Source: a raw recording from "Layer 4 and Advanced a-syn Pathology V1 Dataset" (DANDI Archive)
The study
Alpha-synuclein preformed fibrils, which seed Lewy-like aggregates, were injected into mouse primary visual cortex (V1), and neuronal calcium was imaged there in vivo, in layer 4 at 3-6 months and in Thy1-jRGECO1a mice at an advanced stage, 11-13 months.

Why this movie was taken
It is one of many recordings, not chosen for what it shows. It is a visual stimulation run (labelled DG, read as drifting gratings) in live Thy1-jRGECO1a mouse 1232, 11 months after injection. The file does not say whether this mouse got fibrils or was a control. Two-photon imaging of jRGECO1a, a red calcium indicator in excitatory neurons, brighter when they fire; it does not label aggregates. Left: fluorescence, fixed contrast. Right: dF/F of the same field against each pixel's 30th percentile, 0% black to +65% white; fine speckle is noise, embossed edges are tissue motion. Clip 0-59.6 s, 150 frames, each averaging 4 raw frames taken at 10 Hz (raw frames 376-975 of 1500), aligned and smoothed, so fast events are blurred. Stimulus times and scale are not stored; the picture may be rotated or mirrored.

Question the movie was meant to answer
Which cells in this field change their calcium signal during the run, when, and how strongly?

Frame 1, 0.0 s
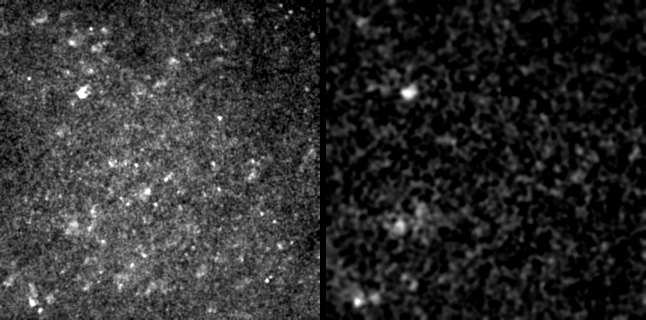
This is the visual cortex of a living Thy1-jRGECO1a mouse, where excitatory neurons carry a red calcium indicator. When such a neuron spikes, voltage-gated channels admit calcium, jRGECO1a binds it and brightens, and the signal decays as pumps and buffers clear the ion, so a bright cell is one that fired within roughly the last second. In healthy V1, many excitatory cells prefer particular grating orientations or directions, and firing is sparse because local inhibition restrains the rest. The recording tests which neurons still respond at an advanced stage after injection, but this animal's treatment is unknown and aggregates are unlabelled.

The clip opens mid-run with a small subset already active. One compact cell stands far above its own baseline, a second bright cell with a fainter neighbour is active near the field's edge, and a broader, weaker rise between them spans a probable soma and adjacent patches, perhaps neuropil. Most of the tissue stays within noise. Many sharp puncta are bright in fluorescence yet absent from dF/F, so they are not rising now; they are probably indicator trapped in lysosomes, known for jRGECO1a, or age-related lipofuscin. Without stimulus times, evoked and spontaneous firing cannot be separated.

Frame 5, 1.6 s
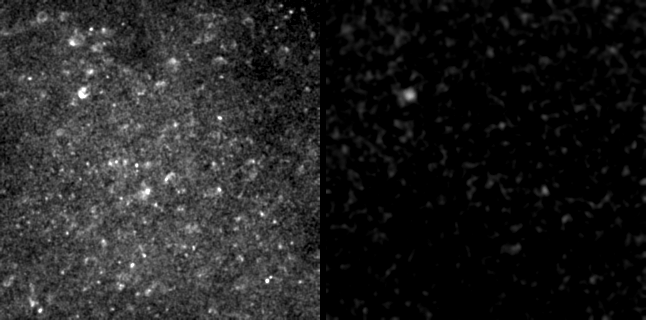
The active ensemble is falling quiet. The pair of cells near the field's edge and the broader patch between them and the compact cell fade together, weakening by 0.4 s and almost lost in noise by 0.8 s. In the visual cortex of other Thy1-jRGECO1a mice, the signal halves within about 110-180 ms of a response ending [PMC6181368], so these neurons probably stopped firing at about the start of the clip, and pumps and buffers then cleared their calcium. With clearance that fast, a cell that stays bright for a second is one that keeps spiking. The compact cell does this: it sinks from the display limit to about 34% by 1.2 s and turns up again to about 45% at 1.6 s, which suggests renewed spikes.

The surrounding tissue dims by about 7% and drops below baseline, perhaps as neuropil input wanes. Ring-shaped somata, with indicator kept out of the nucleus, stand out better against it. The sharp puncta keep their brightness throughout, which argues against a focus shift and supports a source for them that does not follow spiking.

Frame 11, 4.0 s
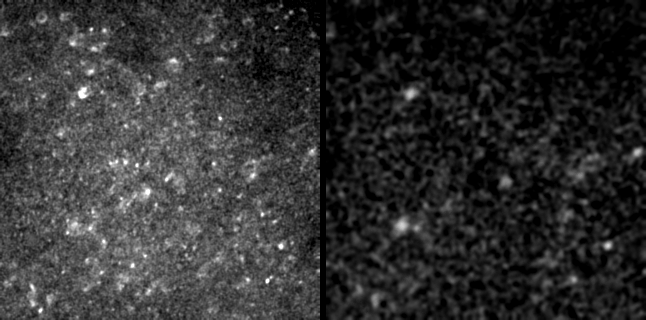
A second, more widely distributed set of neurons is becoming active as the lull ends. The compact cell climbs to a peak at about 2.0-2.4 s, drops by 2.8 s, then creeps up again, as expected of a neuron that fires a second volley and never falls quite silent.

From 3.2 s, small sources toward one side of the field brighten, followed by a diffuse patch near them. Between 3.6 and 4.0 s a soma on the opposite side rises abruptly with a fainter neighbour, where the broad patch lay at the start, so that patch probably included these same two cells. A central cell rises more slowly. The staggered onsets suggest separately recruited cells.

The surrounding tissue climbs too, by about 10% of its brightness from its low point, mostly after 3.2 s and least along one margin, as expected if axons and dendrites in the neuropil share a stimulus- or arousal-driven input. Almost all puncta hold their brightness through this rise, so it comes from the tissue's calcium signal rather than from a change of focal plane.

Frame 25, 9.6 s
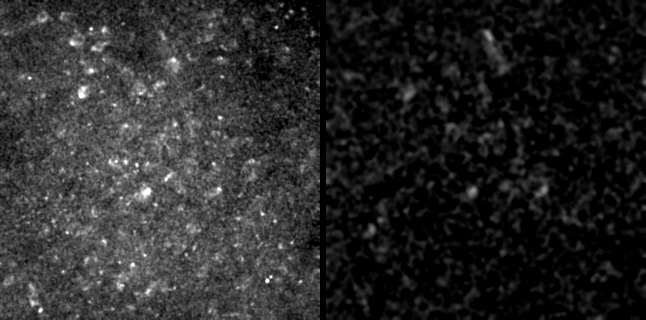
The compact cell now fires its most prolonged response so far. It first swells with the field-wide rise to about 62% at 4.4 s and dips to about 45% at 5.2 s. It then holds at the +65% display limit from about 6.0 to 8.0 s before falling to about 29% by 8.8 s. With an indicator that clears within a few hundred milliseconds, a plateau of about 2 s means repeated firing. Neuropil eases while the plateau builds and the puncta stay steady, so neither a field-wide input nor a focus shift explains it. Orientation-selective drive could, but stimulus times are missing.

The soma recruited near 4.0 s peaks at the display limit at 4.4 s with its neighbour, sinks by 5.2 s, and rises again more weakly at 6.4-7.6 s. A marginal cell is active at 4.8-5.6 s and again at 8.4 s. A pair near the field's edge fires strongly at 8.0-8.8 s as the compact cell declines, so activity passes between cells.

At 9.2-9.6 s a faint streak runs toward a persistently bright soma, where a weaker rise appeared at 5.2 s. It may be a dendrite of that soma carrying calcium. Two spots at 9.6 s lie over persistent puncta and stay uncertain.

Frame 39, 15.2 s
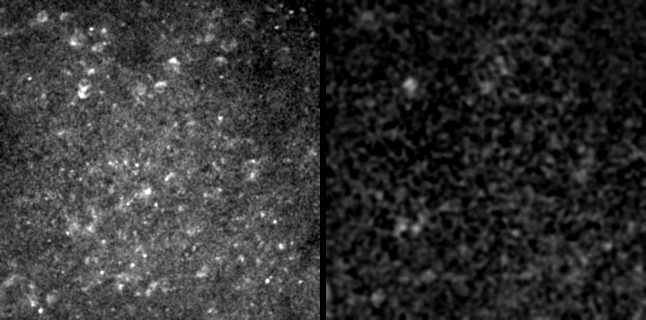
A single neuron responds strongly again. The compact soma that burst earlier rises to about 58% by 10.0 s and to the display limit at 10.4-10.8 s, then holds near 47% from 11.6 to 12.4 s and is low by 13.2 s. A decline this slow outlasts the indicator's own decay, so a strong volley was probably followed by about a second of weaker firing. Its neighbours do not brighten with it at 10.4 s. At 11.6-12.4 s three separated cells rise together, one to about 41% and the others to about 30%, while a diffuse central patch comes and goes, perhaps neuropil. By 14.4 s the field is nearly silent except for a small second rise in the compact soma, which began at 14.0 s.

The streak from 9.6 s returns at 13.2 s, this time with the persistent soma at its end also raised, which strengthens the case for a dendrite of that cell. At 15.2 s the signal lies over an adjacent ring-shaped soma, not the compact one. A pair rises to about 37% elsewhere, in the place of the soma and neighbour that were active at 4.4 s. The puncta have not faded, so these may be real responses, though the broad neuropil rise beneath them adds to both.

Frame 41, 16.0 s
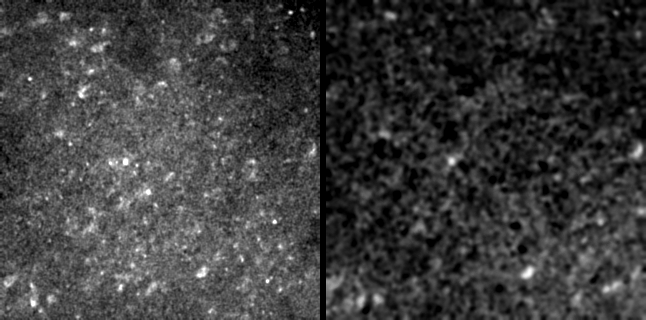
A different set of cells brightens as the lull ends, while the cell that dominated earlier stays near baseline. One soma was already faintly visible in fluorescence at 15.2 s. It rises clearly by 15.6 s and further by 16.0 s, while a cell at the field's edge follows a similar course, weaker at first and then strong. Successive increases in cells that stay in place fit calcium building up over several spikes. A few weaker sources near the field's margins also rise.

The neuropil brightens around them by about 10%, up to three times more on their side of the field than on the far side, so local axons and dendrites may share a stimulus- or arousal-driven input, as suggested near 4.0 s.

The focal plane begins to shift at 15.6 s: about one punctum in seven has faded by 16.0 s, leaving dark holes in dF/F, and ring-shaped somata blur. This is a small displacement, but it coincides with the brightening of the soma and the edge cell, so depth and firing cannot yet be separated for either. The soma and neighbour flagged at 15.2 s were still raised at 15.6 s before fading. A central spot that flares at 16.0 s sits among persistent puncta, so I would not call it a firing cell.

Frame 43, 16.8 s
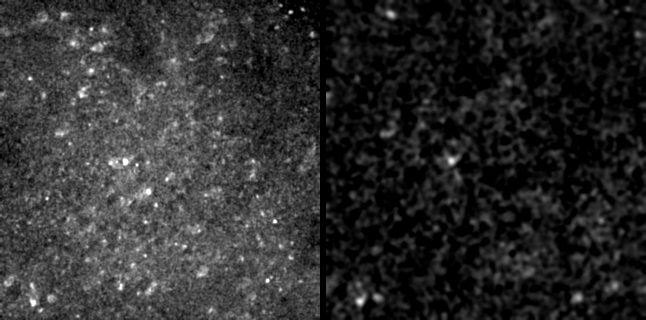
The ensemble recruited around 16.0 s falls quiet almost as soon as it peaks. The soma that rose through 15.6-16.0 s and the cell at the field's edge both weaken by 16.4 s and are near baseline by 16.8 s. This course fits jRGECO1a releasing calcium after a brief volley, with little further spiking. The soma remains faintly visible in fluorescence, so it has not simply left the focal plane; the edge cell is harder to follow.

The neuropil around them dims too, most steeply after 16.4 s, suggesting that a shared input is waning. The puncta are dimmest at 16.4 s and only partly recovered by 16.8 s, so the plane is still displaced while the two cells weaken, then starts to return. Refocusing may therefore account for some of the final loss, but not for its start.

One small source near the margin is raised at 16.4 s and holds at 16.8 s. It sits where a marginal cell was active at 5.2 and 8.4 s, so it is probably the same neuron, firing again. The central spot and a corner pair also persist, but they lie among bright puncta and the plane has moved, so their firing remains uncertain.

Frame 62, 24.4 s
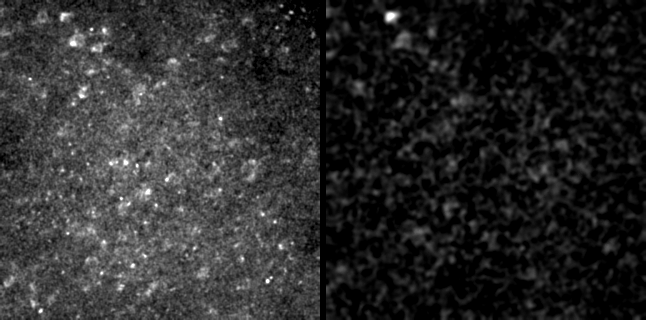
Activity here comes as brief responses on top of a neuropil signal that collapses and then recovers. From 17.2 to 18.0 s almost the whole field falls to or below baseline. Three well-separated neurons then rise together at 19.2-20.0 s, to about 50%, 60% and 43%. They lie where three cells rose weakly together at about 12 s, so a common input or visual preference is likely. Most have faded by 20.8 s, when the neuropil brightens almost everywhere, so they did not simply follow the broad rise. One of them fires again alone at 22.4 s.

The soma that brightened at 16.0 s is weakly raised at 20.8 s, clearer at 21.6-22.0 s and nearly back to baseline by 23.2 s. Some puncta dip at 21.2-21.6 s, so a small depth change accompanies it, as it did before.

The central spot rises at 21.6 s and stays at the display limit through 22.8 s, after the puncta have recovered, before fading by 24.4 s. That persistence with a steady plane makes a firing cell or process there likely. At 24.0-24.4 s the marginal cell from 16.8 s brightens strongly after intermittent rises, with a weaker patch beside it, while the puncta hold steady, so it is probably spiking repeatedly.

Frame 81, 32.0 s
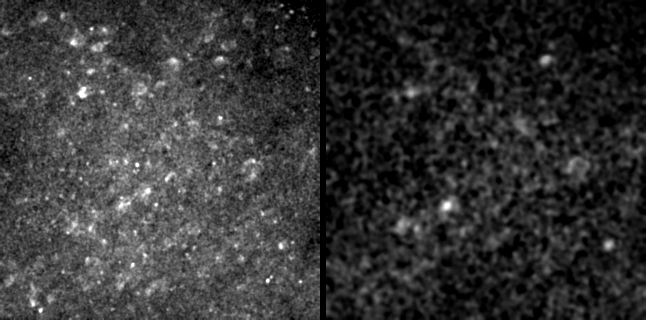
The three neurons that rose together near 19.6 s become active, fall silent, then become active again. Two compact somata rise strongly by 26.8 s and hold the display limit at 27.2-28.0 s, joined by a weaker cell toward the margin at about 46%. All three are at or near baseline by 29.6 s, when the whole field is quiet. By 31.6-32.0 s all three are up again, the marginal cell as strong as before and one soma weaker. Repeated spiking explains plateaus of nearly a second. With about 12 s and 19.6 s, this makes four joint episodes, so a common input or shared visual preference is now a good explanation. The puncta stayed steady in both of these episodes, so a focus shift is not.

At 32.0 s the neuropil also rises broadly. The compact soma is active again at about 43%, its clearest response since it fell quiet near 15 s. The soma and neighbour from 4.4 s also rise, and a ring-shaped soma shows weakly. With the plane stable, these are probably calcium signals, though the broad rise adds to the weaker ones.

The marginal cell flagged at 24.4 s stays at the limit to 25.2 s, then falls to about half that by 26.0 s, as expected once its spiking stops.

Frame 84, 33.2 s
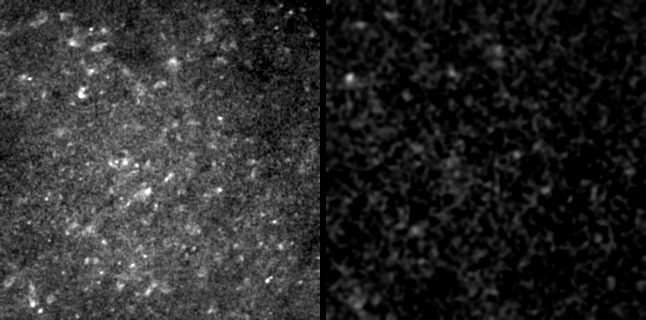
The group of three switches off again within about a second, but not in step. One soma has sunk to about 30% by 32.4 s. The brightest is still at about 54% then and falls to 27% by 32.8 s, and the marginal cell leaves only a trace at 32.8 s. These staggered declines suggest that each cell stopped spiking at its own time, with calcium clearance following. The soma and neighbour from 4.4 s, which lie near the brightest soma, strengthen slightly to nearly 50% at 32.4 s, hold to 32.8 s and are faint by 33.2 s, so they probably received slightly later input. The compact soma fades over the same second.

The neuropil sinks with them, much of it to or near baseline by 33.2 s, perhaps as shared drive wanes. The puncta keep their brightness throughout, so this loss is a fall in signal and not a change of plane. The ring-shaped soma dims in step with the neuropil around it, which leaves its own firing undecided.

One small source near the opposite margin brightens from 32.8 s to 33.2 s. It adjoins a persistent punctum, so firing is unproven.

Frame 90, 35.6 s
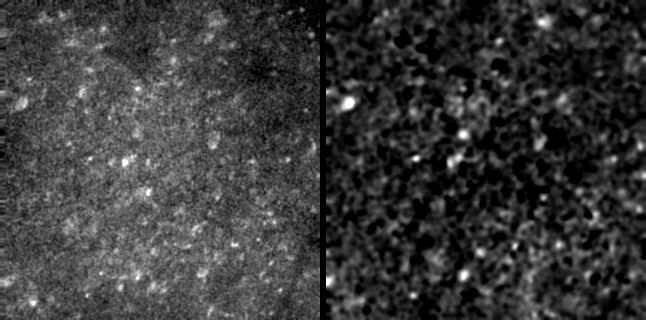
The network stays largely quiet until 34.8 s, with only isolated sources active, and then the tissue shifts. The central spot that fired near 22 s brightens again at 33.6 s, peaks at 34.0 s and dips by 34.4 s, while the surrounding puncta stay in view. A focus change explains that rise poorly, so a cell or process there probably fired. A corner source is raised from 34.0 to 34.8 s and then fades, perhaps after a few spikes, and one of the group of three rises modestly alone at 34.4 s. The small marginal source from 33.2 s is already faint by 33.6 s.

From 35.2 s the neuropil signal climbs, and by 35.6 s many sources flare together, including a marginal soma and a spot beside the central one. Meanwhile about a third of the puncta have faded at 35.2 s and nearly three quarters by 35.6 s, leaving dark holes. This is by far the largest displacement so far. Brain movement in depth, perhaps with the animal moving, probably accounts for most of these flares. The marginal soma is the most cell-like of them, but it too comes into view during the shift.

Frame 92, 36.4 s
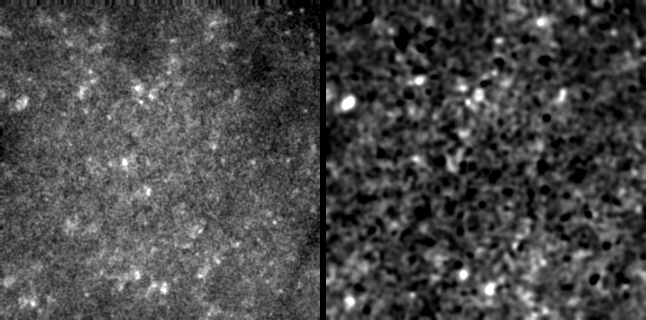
The tissue is at its furthest from the original plane, and different cells are now being sampled. About four in five puncta have faded at 36.0-36.4 s, so what appears and disappears here mostly reports depth. The marginal soma picked out at 35.6 s stays very bright through 36.0 and 36.4 s, showing bright cytoplasm around a darker nucleus. Sustained calcium from repeated spikes would fit, but so would a steadily bright cell carried into the focal plane, because its whole outline emerged as the plane moved.

The spot beside the central one peaks at 36.0 s and is much weaker by 36.4 s, while sharp puncta emerge near the opposite margin and in a central cluster. Their dF/F flares match new structures in fluorescence, so I would not count them as responses. The soma and edge cell that brightened with the smaller shift at 16.0 s are raised again, which makes depth a likely cause for them too.

The neuropil brightens progressively, to about 16% above its baseline. Axons and dendrites may be receiving more visual or arousal-related input, perhaps with the animal moving. But synapse-sized structures in mouse visual cortex can change brightness through axial shifts of several microns alone [PMC7318612], so the changing plane may produce much of this rise.

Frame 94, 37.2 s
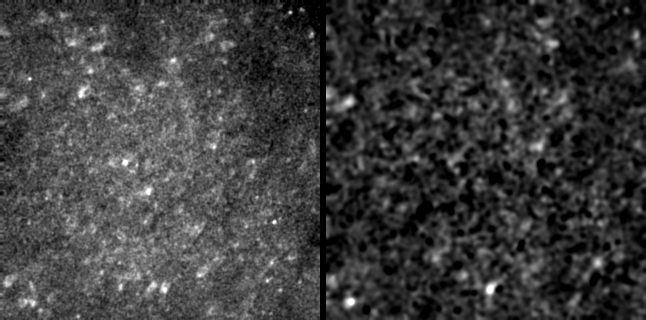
The tissue is moving back toward its original plane, and the flares that came with the shift are receding. The marginal soma is still at the display limit at 36.8 s and dims only to about 56% by 37.2 s, while the faded fraction of puncta shrinks from about four fifths at 36.4 s to two fifths. Its dimming keeps company with that return, so calcium clearance after spiking is possible but not needed to explain it. The spot beside the central one and most of the central flares have already faded by 36.8 s, as expected if they lay deeper or shallower than the marginal soma.

The neuropil holds its peak to 36.8 s and then falls, perhaps as shared visual or arousal-related input wanes, though returning focus probably contributes because puncta reappear and dark holes shrink over the same interval.

Two sources near the opposite margin stay raised, but both coincide with bright structures brought in by the shift, so they may be displaced in depth rather than firing. A small source nearby appears at 37.2 s, and one frame cannot establish a response.

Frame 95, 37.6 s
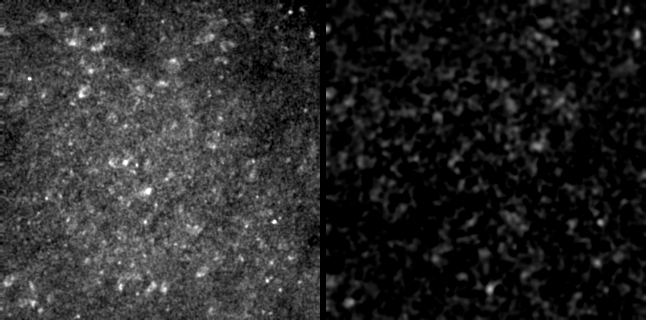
The local network drops into another lull, and the tissue signal falls broadly to or below baseline within 0.4 s, by about 11%. The marginal soma leaves only a trace in dF/F and dims further in fluorescence. Calcium clearance without renewed spiking could do this, but the cell is also leaving the focal plane: faded puncta drop from about two fifths to one quarter over this same step, so refocusing is under way and not yet complete.

Neuropil sinks across nearly the whole field, not just around active cells. Axons and dendrites may have lost a shared visual or arousal-related drive, while the returning plane removes the bright structures that the shift brought in. The two cannot be separated here.

The two sources near the opposite margin weaken along with everything else, which supports withholding them as firing cells. The small source nearby persists only weakly, so it still does not amount to a clear response.

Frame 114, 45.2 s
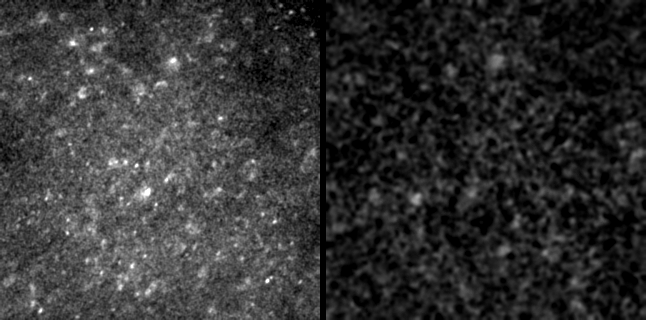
The lull gives way to a relay of brief responses, with different neurons active in turn. By 38.4-39.2 s a source that was faint at 37.6 s has risen to the display limit, with another near the lower levels of focus at about 63%, and two of the earlier group of three rise together more weakly. About one punctum in ten is still displaced then, so the returning plane may add to these. A corner soma starts with them but outlasts them, peaking at 40.0-40.4 s before fading by 41.6 s.

The compact cell then returns with one of its strongest responses: about 40% at 41.6 s, at the display limit from 42.0 to 43.2 s, and down to 27% by 44.0 s. The plane is stable and the neuropil stays low, so repeated spikes in this one cell are the best explanation, without a field-wide rise. As it falls, another cell climbs to the display limit at 44.0 s, with two others near the margins at about 50%. Distinct stimulus preferences could produce this sequence, as could spontaneous firing.

By 45.2 s the field is nearly quiet again: a persistent soma brightens modestly and the neuropil lifts by about 6%. An elongated structure seen at 38.8-40.0 s is probably a process passing through focus.

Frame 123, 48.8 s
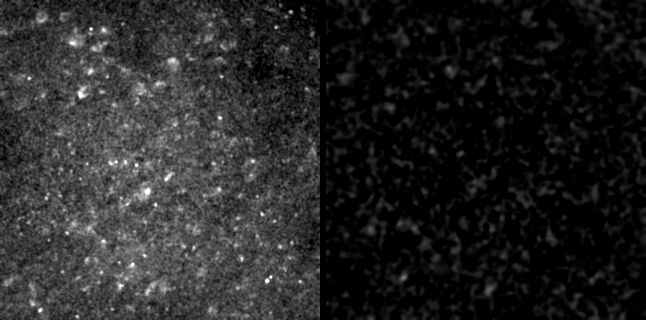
A small group of neurons is active in sequence, and then the network falls into a lull. At 45.6 s the persistent soma and a few scattered sources are still modestly raised, but by 46.4 s they are lost and the neuropil has sunk. One marginal soma, already active at 44.0 s, now reaches about 63%, so it probably fired without field-wide drive. It weakens from 47.2 s, while a second source along the same margin strengthens to about 60% at 48.0 s. The soma and neighbour that were active at 4.4 s and 32.4 s rise again from 47.6 s, this time with the neighbour leading at about 58% and the soma at 34%. The pair can therefore fire together yet in different proportions, which suggests overlapping but distinct inputs.

These opposite courses fit cells spiking at different times. Hardly any puncta fade during this interval, so a focus shift explains them poorly. The ring-shaped soma that sharpens at 47.6-48.0 s may simply brighten as its cytoplasm fills with calcium, but its signal is too weak to call. By 48.8 s nearly everything is at or below baseline, consistent with calcium clearance once firing stops.

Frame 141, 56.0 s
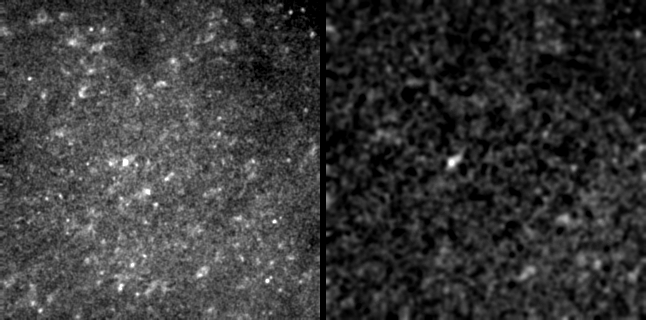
The network leaves its lull through one local cluster, which fires in two rounds. The soma of the earlier pair is faintly active at 50.0 s, strong by 51.2 s and at the display limit at 51.6-52.4 s, while its neighbour rises to about 57% at 52.0 s. Both sink to about 30% by 52.8-53.2 s, then rise together again to about 45% at 53.6-54.4 s and are lost by 56.0 s. Another nearby source joins the first round, peaking at about 59% at 52.4 s, and a second marginal source joins the second round. Repeated spikes with calcium clearance between fit this course, since the puncta stay steady and the neuropil stays fairly low. The compact soma also fires modestly, to about 40% at 50.4 s, just before the cluster peaks. A ring-shaped soma across the field brightens only near 51.2 s and is too weak to call.

At 56.0 s the neuropil rises broadly, perhaps through shared visual or arousal-related input, and the central source that fired near 22 and 34 s flares again, larger than the punctum it overlies. About one punctum in ten has faded, leaving dark holes, so a small focus shift could explain part of both rises.

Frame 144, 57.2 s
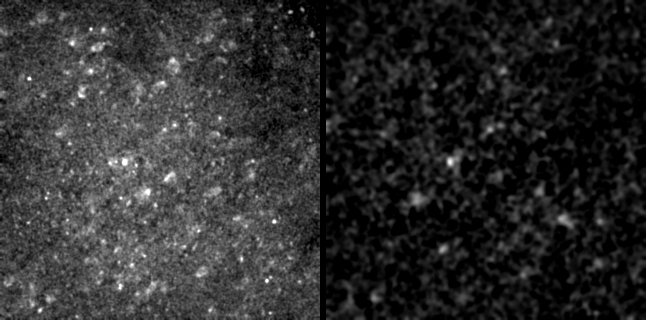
A few sources fire or come into view on top of the broad rise, then fade. A soma that was weakly raised at 56.0 s becomes very bright by 56.4 s, holds through 56.8 s and is down to about 40% by 57.2 s, while a small source beside it rises with it. The central source stays at the display limit to 56.8 s and is still at about 57% at 57.2 s. A volley of spikes followed by calcium clearance would fit both.

The neuropil peaks at 56.4 s, about 12% above baseline, eases by 56.8 s and is back close to baseline by 57.2 s. Puncta fade most at 56.4 s, about one in four, and have largely returned by 57.2 s. The central source outlasts that shift, so firing is likely for it. For the soma it is plausible, because it is still strong as the puncta begin to recover. The soma and edge cell from 16.0 s also brighten here, but they have now done so at 16.0, 35.6 and 56.4 s, each time with the plane displaced. They are therefore more likely to be structures carried into focus than cells whose firing is proven.

A diffuse patch and a small source that appear at 56.8 s persist weakly, perhaps as late responses.

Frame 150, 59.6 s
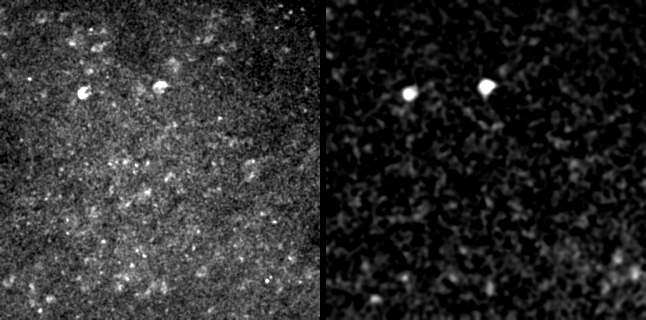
Two neurons fire together in the strongest paired response of the clip. One is the compact soma that has burst repeatedly; the other, nearby, had shown at most about a third of this brightness ratio until now. Both rise to about 52% by 58.4 s and reach the +65% display limit by 58.8 s, where they stay until the clip ends at 59.6 s; the partner's fluorescence is then at least 80% above its own baseline. Cytoplasm brightens around a darker nuclear region, as expected of calcium-loaded cells. Repeated spiking probably sustains this plateau, because calcium from a single spike should have decayed noticeably. A shared stimulus preference or common input could explain the near-simultaneous onset, but one joint episode cannot distinguish these from coincidence.

The neuropil climbs by about 8% from its low at 57.6 s to 58.8 s and is mostly down again by 59.6 s while both cells stay bright, so their response outlasts the broad rise. The puncta hold steady, so a focus shift does not explain it. The diffuse patch from 56.8 s strengthens to about 58.4 s and is nearly gone by 59.2 s, making a weak late response likelier. Several small sources near the margins also rise to 40-50% at 58.8 s and may be weaker responders.

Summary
Excitatory neurons in this visual cortex fired in sparse bouts, many of them by the same few cells, over a neuropil signal that swelled and sank. Spikes admit calcium, jRGECO1a brightens, and clearance dims the cell once firing stops; in Thy1-jRGECO1a cortex that takes only a few hundred milliseconds [PMC6181368], so plateaus mean repeated spiking. One compact soma dominated: it was active at 0-2.4 s, at 4.4 s, at 6.0-8.0 s and at 10.0-12.4 s, was mostly quiet from about 15 to 30 s, rose modestly at 32.0 s, burst again at 42.0-43.2 s, rose modestly at 50.4 s, and ended at the display limit with a nearby partner at 58.8-59.6 s. Three separated cells rose together weakly near 12 s and clearly near 19.6, 27.6 and 32.0 s; two of them did so again at 39.2 s. A soma and its neighbour were active at 4.4, 32.4, 48.0, 52.0 and 54.0 s. A marginal cell peaked at 24.4-25.2 s. Tissue shifted strongly in depth at 35.2-37.6 s, taking until about 40 s to settle, and slightly near 16.4, 21.4 and 56.4 s. Elsewhere the plane was stable.

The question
Largely yes for which cells, when and how strongly. The clearest responders are the compact soma, the group of three, the soma with its neighbour, the marginal cell at 24.4-25.2 s, the cell at 44.0 s and the late partner. All of these groups contain a cell that reached or nearly reached the +65% display limit, and the late partner rose by at least 80%. The central source near 22 and 34 s is a good candidate. The soma and edge cell at 15.6-16.0 s and the marginal soma at 35.6-37.2 s are doubtful, because they brightened when the plane was displaced. Peaks above the limit are hidden, and spike counts cannot be read. Without stimulus times, responses cannot be assigned to gratings, and with the treatment unknown nothing here shows an effect of pathology.

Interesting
1. The neuropil swells and sinks by about 4% with a period near 4 s, outside the large shift. The same 4-s rhythm emerges when the five other grating runs are combined, from this mouse and others, though not clearly in every run alone. It grows with tissue brightness, so a uniform light leak is unlikely. It is probably the stimulus cycle driving shared visual input, but a periodic instrument effect is possible. I am fairly sure of the rhythm and moderately sure of its cause. Logged stimulus times, and the same recording with a grey screen, would test it.

2. The group of three behaves like an ensemble: its members rise together across at least four episodes, with pair correlations of about 0.5-0.7, while the plane is steady. Co-active ensembles are known in normal visual cortex [PMC8376248], and in mouse somatosensory cortex fibril seeding raised activity and synchrony [PMC8643497], so synchrony alone cannot tell the two apart here. I am fairly sure of the coactivity and unsure of its cause. Repeated gratings against grey screen, in fibril and control mice, would separate shared tuning from excess synchrony.

3. Many sharp puncta hold their brightness while cells come and go, and fade only when the plane moves, so they make a good built-in depth marker. Most are probably indicator in lysosomes, known for jRGECO1a [PMC4846379], or lipofuscin. Neuropil also rises without any punctum loss, as at 4.4 and 32.0 s, so those rises are not made by displacement; the larger ones at 35.6-36.8 and 56.4 s are mixed. I am fairly confident. Spectral imaging, lysosomal and aggregate staining, and running and pupil records with volumetric imaging would identify the puncta and separate arousal from movement.

